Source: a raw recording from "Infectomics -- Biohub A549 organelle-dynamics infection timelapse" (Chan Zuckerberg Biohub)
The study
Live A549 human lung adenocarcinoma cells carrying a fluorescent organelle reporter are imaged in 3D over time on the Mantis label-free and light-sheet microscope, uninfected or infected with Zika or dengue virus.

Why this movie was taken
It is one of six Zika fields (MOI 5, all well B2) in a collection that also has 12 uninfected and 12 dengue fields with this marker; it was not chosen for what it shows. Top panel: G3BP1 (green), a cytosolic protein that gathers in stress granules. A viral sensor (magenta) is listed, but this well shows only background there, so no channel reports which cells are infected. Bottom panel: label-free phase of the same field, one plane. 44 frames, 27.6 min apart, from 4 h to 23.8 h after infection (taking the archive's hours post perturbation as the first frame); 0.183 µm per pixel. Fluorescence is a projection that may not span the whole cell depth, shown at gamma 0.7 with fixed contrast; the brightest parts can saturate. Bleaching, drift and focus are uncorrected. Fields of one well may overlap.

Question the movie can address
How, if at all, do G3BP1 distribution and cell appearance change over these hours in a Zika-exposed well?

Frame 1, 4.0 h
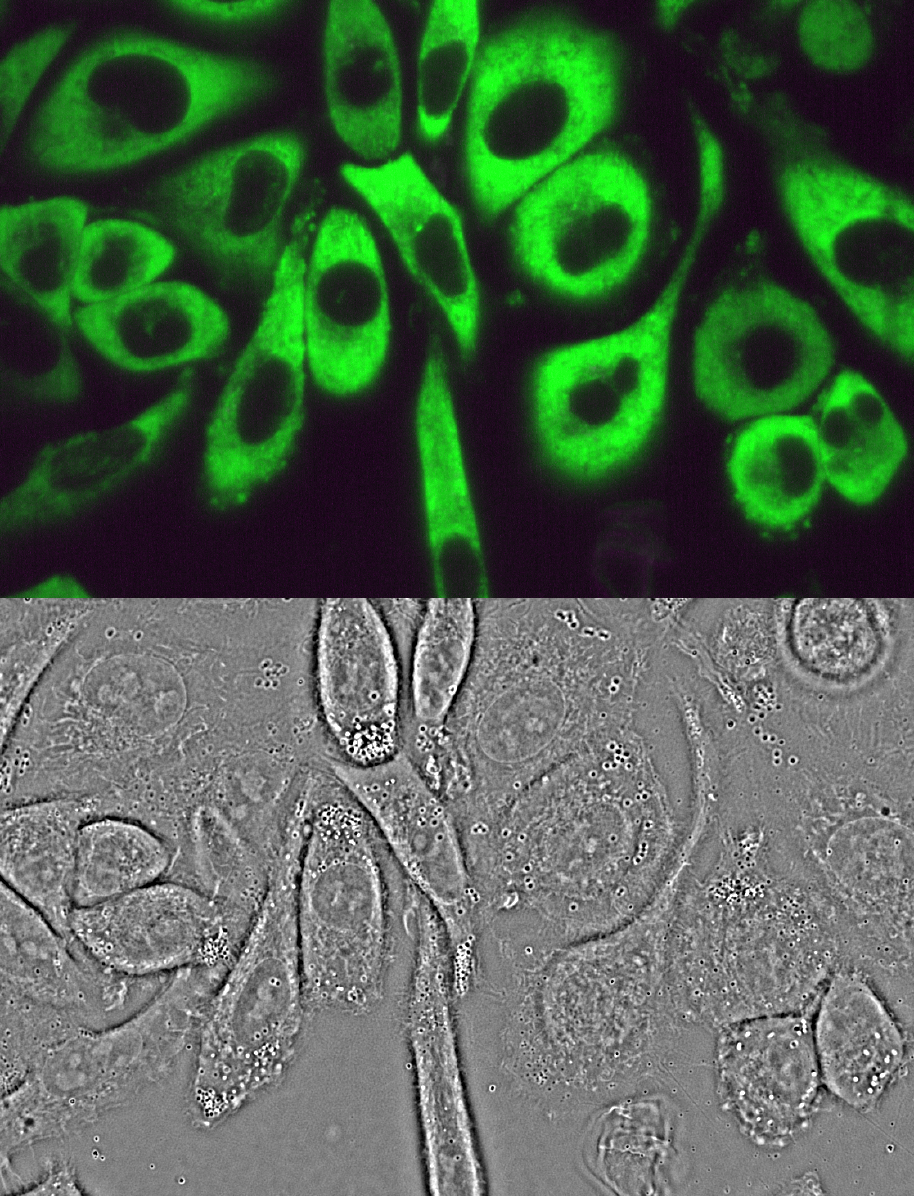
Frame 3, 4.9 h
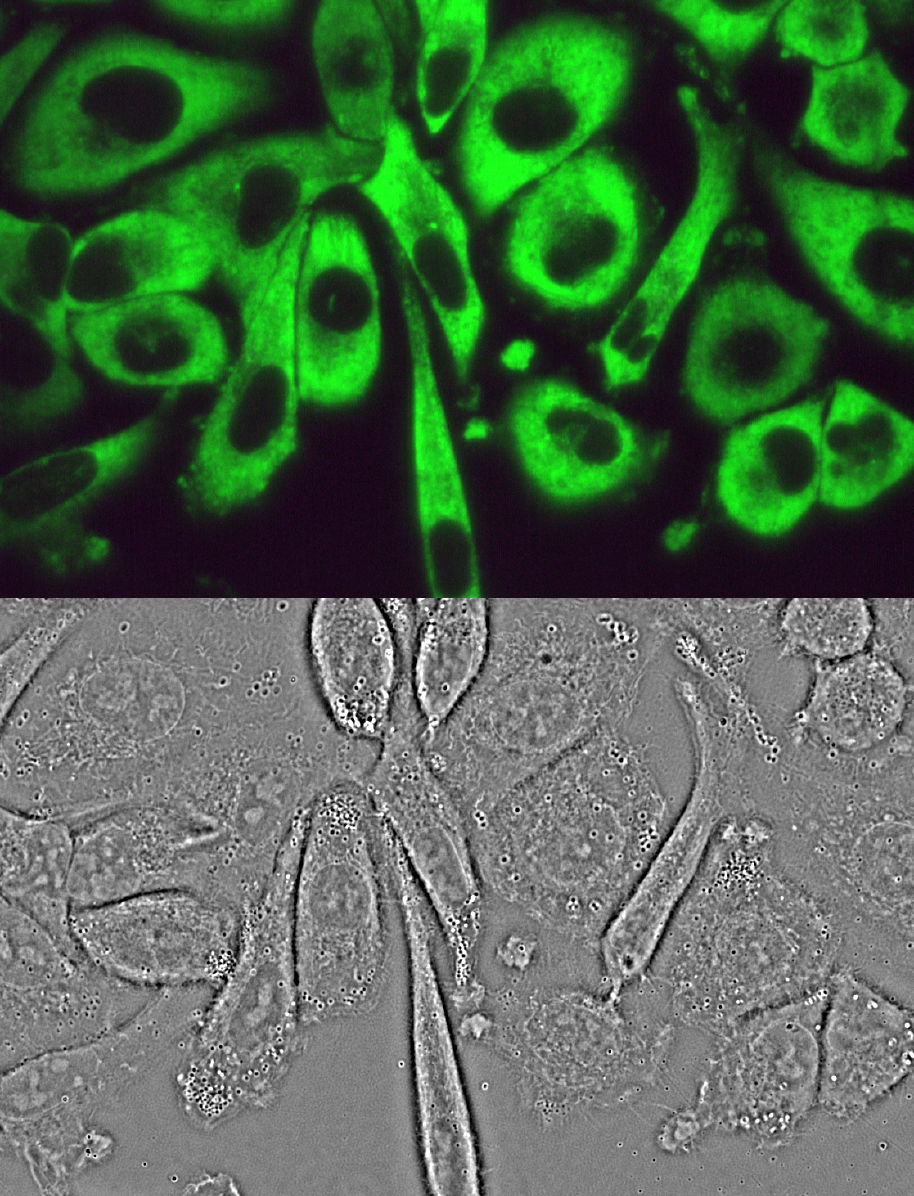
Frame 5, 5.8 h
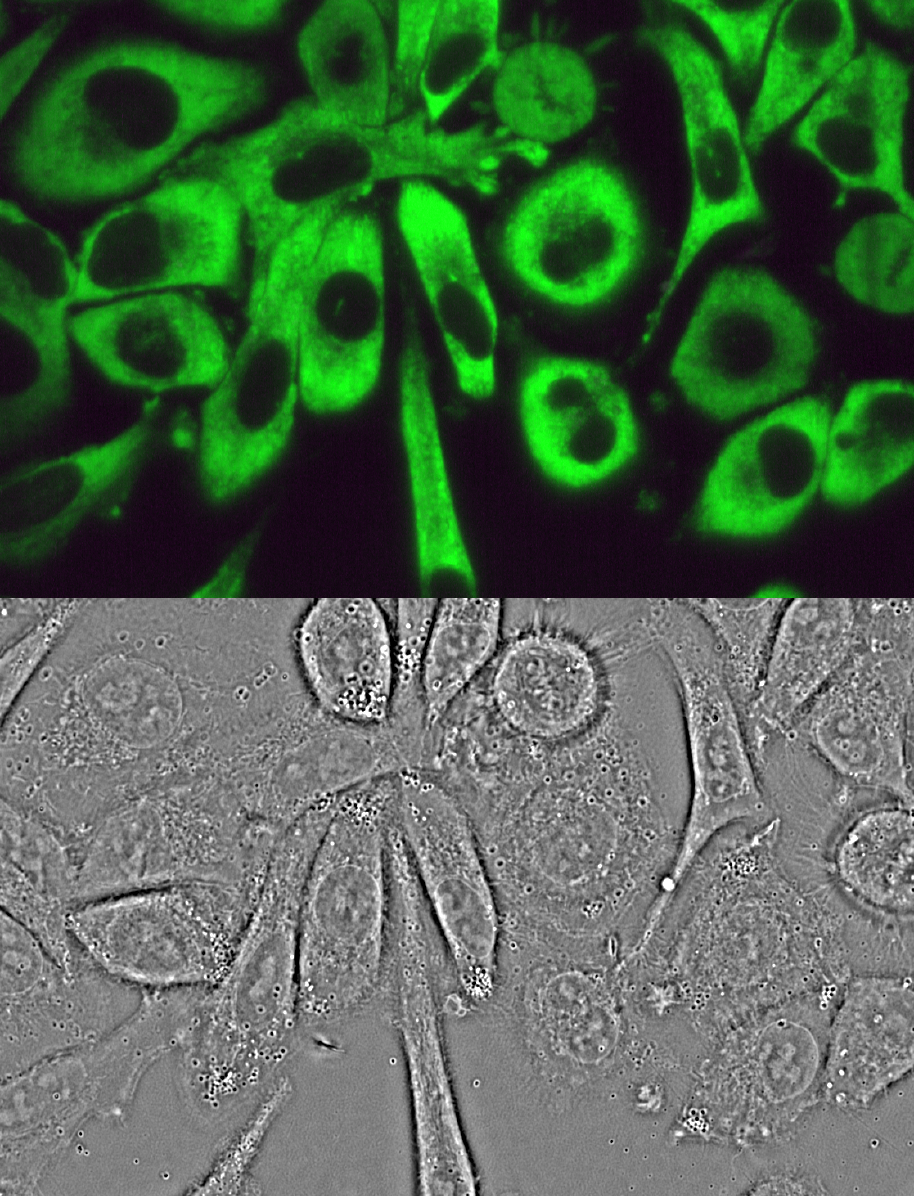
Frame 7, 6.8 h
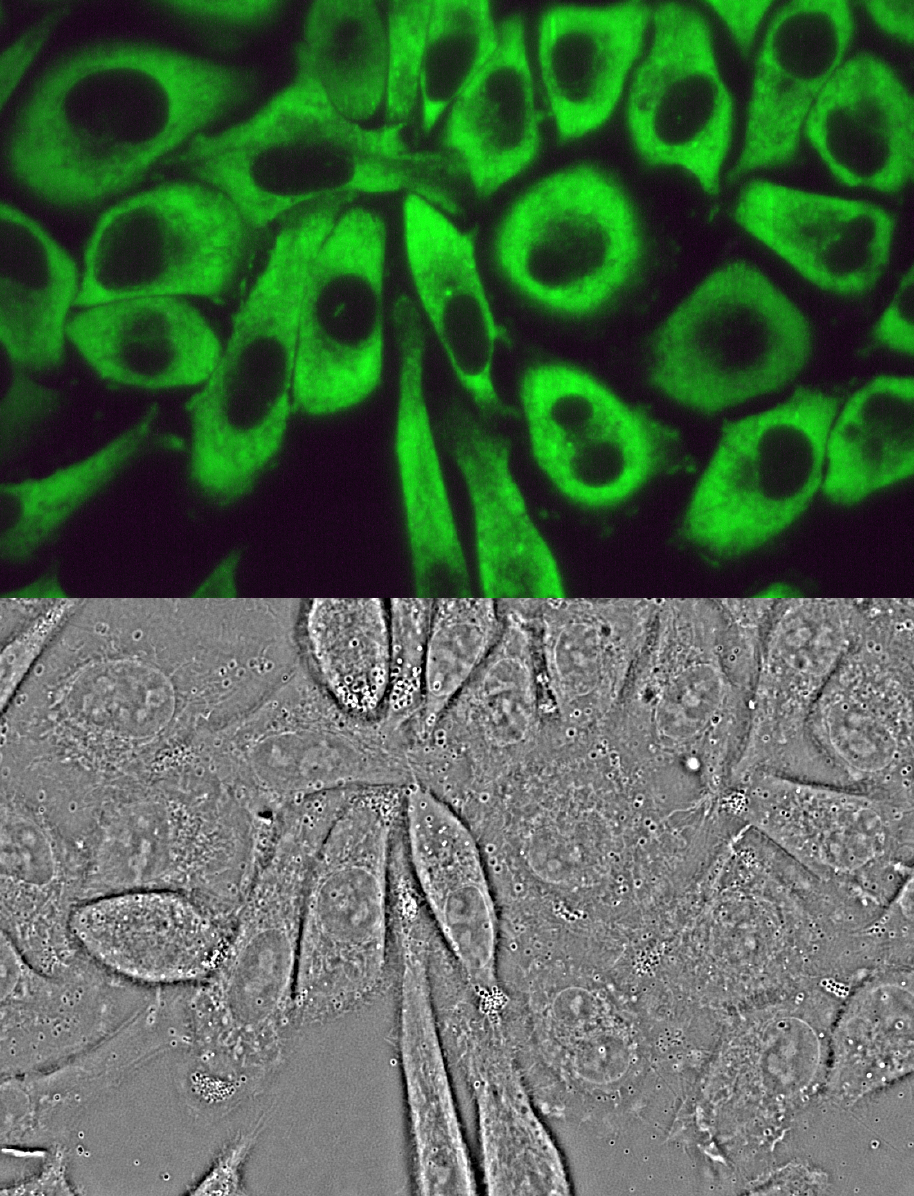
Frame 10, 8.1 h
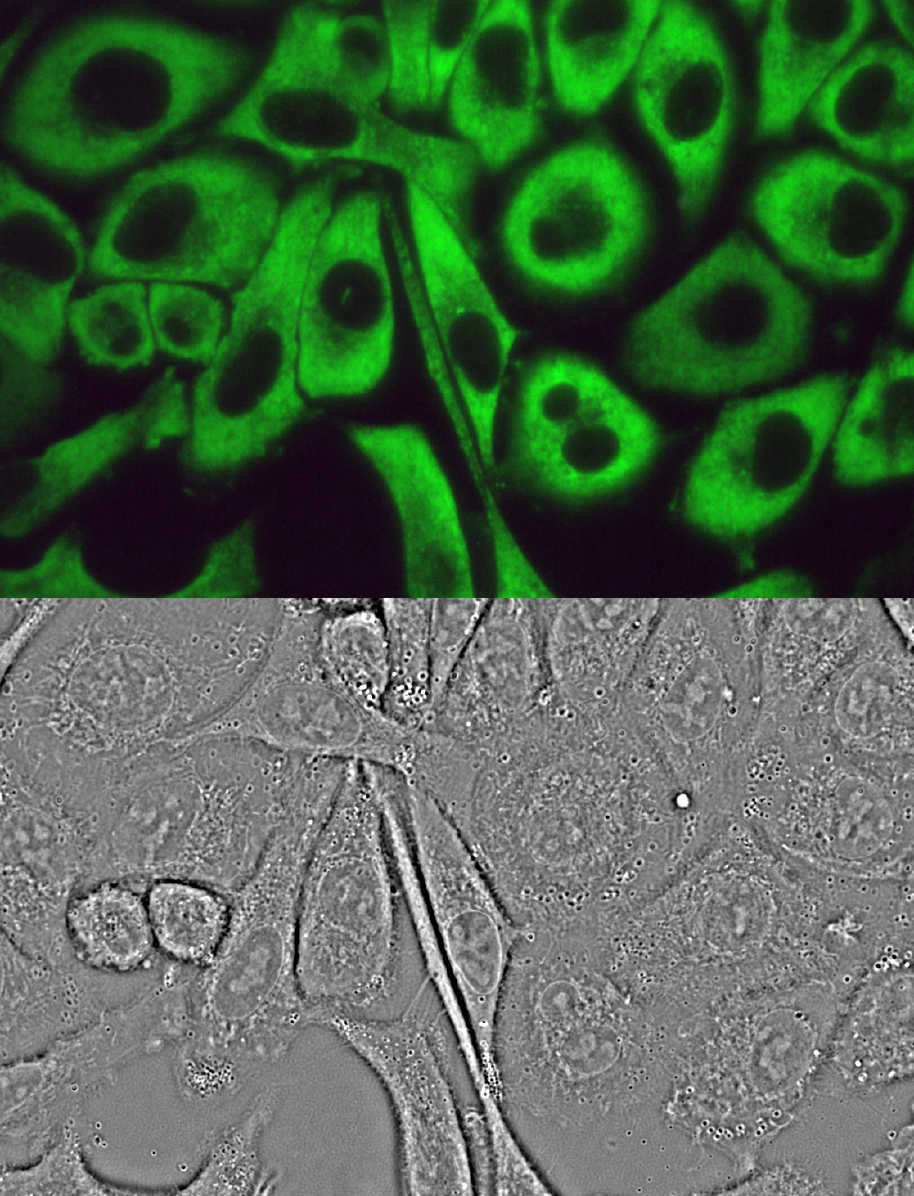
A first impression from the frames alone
Division appears to stop across the field about when granules spread. Seen: the notes and frames record about ten or more mitotic roundings or divisions between 4 h and 16 h, the last being the lower cell that rounds at 15.5 h. From 16.4 to 23.8 h I find no clear sphere with excluded chromosomes that yields two daughters, even among cells that stay smooth and healthy-looking. Inference: cells without G3BP1 granules may also have stopped entering mitosis, so the change in the well could be broader than the granule response. Alternatives: most cells capable of dividing had already divided, density rose, light dose accumulated, or a dim rounded cell at the upper edge was a missed mitosis.

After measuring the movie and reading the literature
Cell division fades late in one Zika-exposed well
In one Zika-exposed well of lung cells, 27 of 30 divisions counted in three fields came before about 16.5 hours, against 15 of 26 in three fields of one uninfected well, but with one well each the virus is not shown to be the cause.

First, what is missing. There is one Zika well and one uninfected well, the count was made by one unblinded eye, and an automatic detector meant to check it failed: it missed most visible mitoses, and its raw hits ran the other way (Zika 6 early/4 late, uninfected 13/4). No channel marks infection or cell-cycle phase.

The first reader's observation holds in the main movie. Ten of ten definite mitoses occur by frame 26 (15.5 h), the last with a visible chromosome plate, and none in frames 29-44. Late round objects are dying cells or cells that stay round for hours. An even spread of ten events would rarely leave so long a silent end (p=0.005), though the window was chosen after looking.

In five other movies the counts for frames 1-28 and 29-44 are Zika 5/0 and 12/3, uninfected 7/2, 4/3 and 4/6. Pooled, 3 of 30 mitoses are late in Zika fields and 11 of 26 in uninfected fields (Fisher p=0.012 on events, a check, treating related cells as independent). One uninfected field falls as the Zika fields do, and removing the most active control raises p to 0.11. Per cell, on a crude nucleus count, the Zika rate drops about six-fold and the uninfected rate is flat. The Zika fields began with a higher rate, so part of the fall may be a lull after a burst. Crowding alone is a weak account, since an equally covered control still divides.

"Stops" fits two of three Zika fields. In the third, three smooth-looking cells divide at about 18-20 h, which counts against a field-wide stop in granule-free cells; granules were not scored per cell, so that wider inference remains open. After 20 h there are no definite mitoses in the Zika fields and six in the uninfected ones.

The fluorescence projection, single phase plane and 27.6 min sampling could miss individual mitoses, but they apply equally to both periods and conditions; they are unlikely to create the contrast.

No paper accompanies the record. The nearest result I opened shows Zika lowering proliferation of neural progenitors at later times (PMC5180086); another reports unscheduled mitotic entry there (PMC9093132). In A549, eIF2alpha phosphorylation rises from 16 h (PMC8265652), which suits the timing but was not tested here. What is left as new is a time course in A549, in one well. A blinded count of all six Zika and twelve uninfected fields, and then more wells, is needed.

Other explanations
1) Chance or well/field differences in growth (about 0.27). For: one well each, p=0.11 without one control field, control 000000 falls 7 to 2 with no virus. Against: same direction in all three Zika fields.
2) Early burst then lull (about 0.14). For: Zika fields began with a higher rate (3.1 vs 2.2 per 100 cell-hours, crude); cells that divided early would not be due again within the movie. Against: only ten divisions seen among roughly 16-30 nuclei counted in the main field, though undivided cells may be slow cyclers.
3) Density or contact inhibition (about 0.07). For: cover in the main field rises 0.47 to about 0.69 and Zika fields hold somewhat more nuclei. Against: cover is flat from about f22, and control 001001 at late cover 0.66-0.67 has three late divisions; its nucleus count is slightly lower, so this is not fully excluded.
4) Light dose, bleaching, focus (about 0.02). Listed timing and contrast are the same in controls; main-movie brightness drifts without hiding phase rounding; Zika 001000 fluorescence dims at f29, f30, f39 but phase stays readable.
5) Missed mitoses at 27.6 min sampling, single-plane phase or partial-depth projection. Applies to both periods and both conditions; daughter pairs stay visible for several frames.

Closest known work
NEAREST OPENED: PMC5180086: Zika in human neural progenitors cuts Ki-67+ cells to about half, lowers thymidine incorporation (24-48 h) and raises abnormal mitoses on live imaging (24-72 h). Same: less proliferation after Zika. Differs: progenitors, later times, quality of mitosis rather than timing of entry. What is left as new is only a within-field time course in A549 before 24 h, from one well.
PMC9093132 (opened): unscheduled mitotic entry and mitotic catastrophe in progenitors; opposite direction for entry.
PMC8265652 (opened): Zika in A549, eIF2alpha phosphorylation from 16 hpi and translation loss at 24 hpi; no division data in the passages read.
PMC8691090 (opened): Zika in A549, IRF2/FAM111A/RFC3; abstract mentions cell-cycle arrest promoting viral replication; no mitosis counts in the passages read.
PMC12913478 (opened): review; NS5 at centrosomes and mitotic defects in progenitors.
Not opened: PMC3360651 (RSV matrix protein, G1 arrest in A549, abstract); PMC6613768 (Zika and stress granules); PMC7349056 (RIG-I, interferon and death in Zika-infected A549).

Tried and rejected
Two automatic round-cell detectors: the second gave Zika 6/4 and uninfected 13/4, opposite to the eye count, but missed all mitoses in two Zika fields and hit persistent round or dying cells, so it was rejected as insensitive. Field overlap by cross-correlation: only weak peaks at small overlap; no duplicated events evident, overlap not strictly excluded. Density as sole cause: control 001001 at similar cover still divides. Saturation (about 1% at the start, negligible later) and brightness drift: not enough to hide rounding in phase. Persistent round cells (main top edge; bright cell in control 001000): not counted.

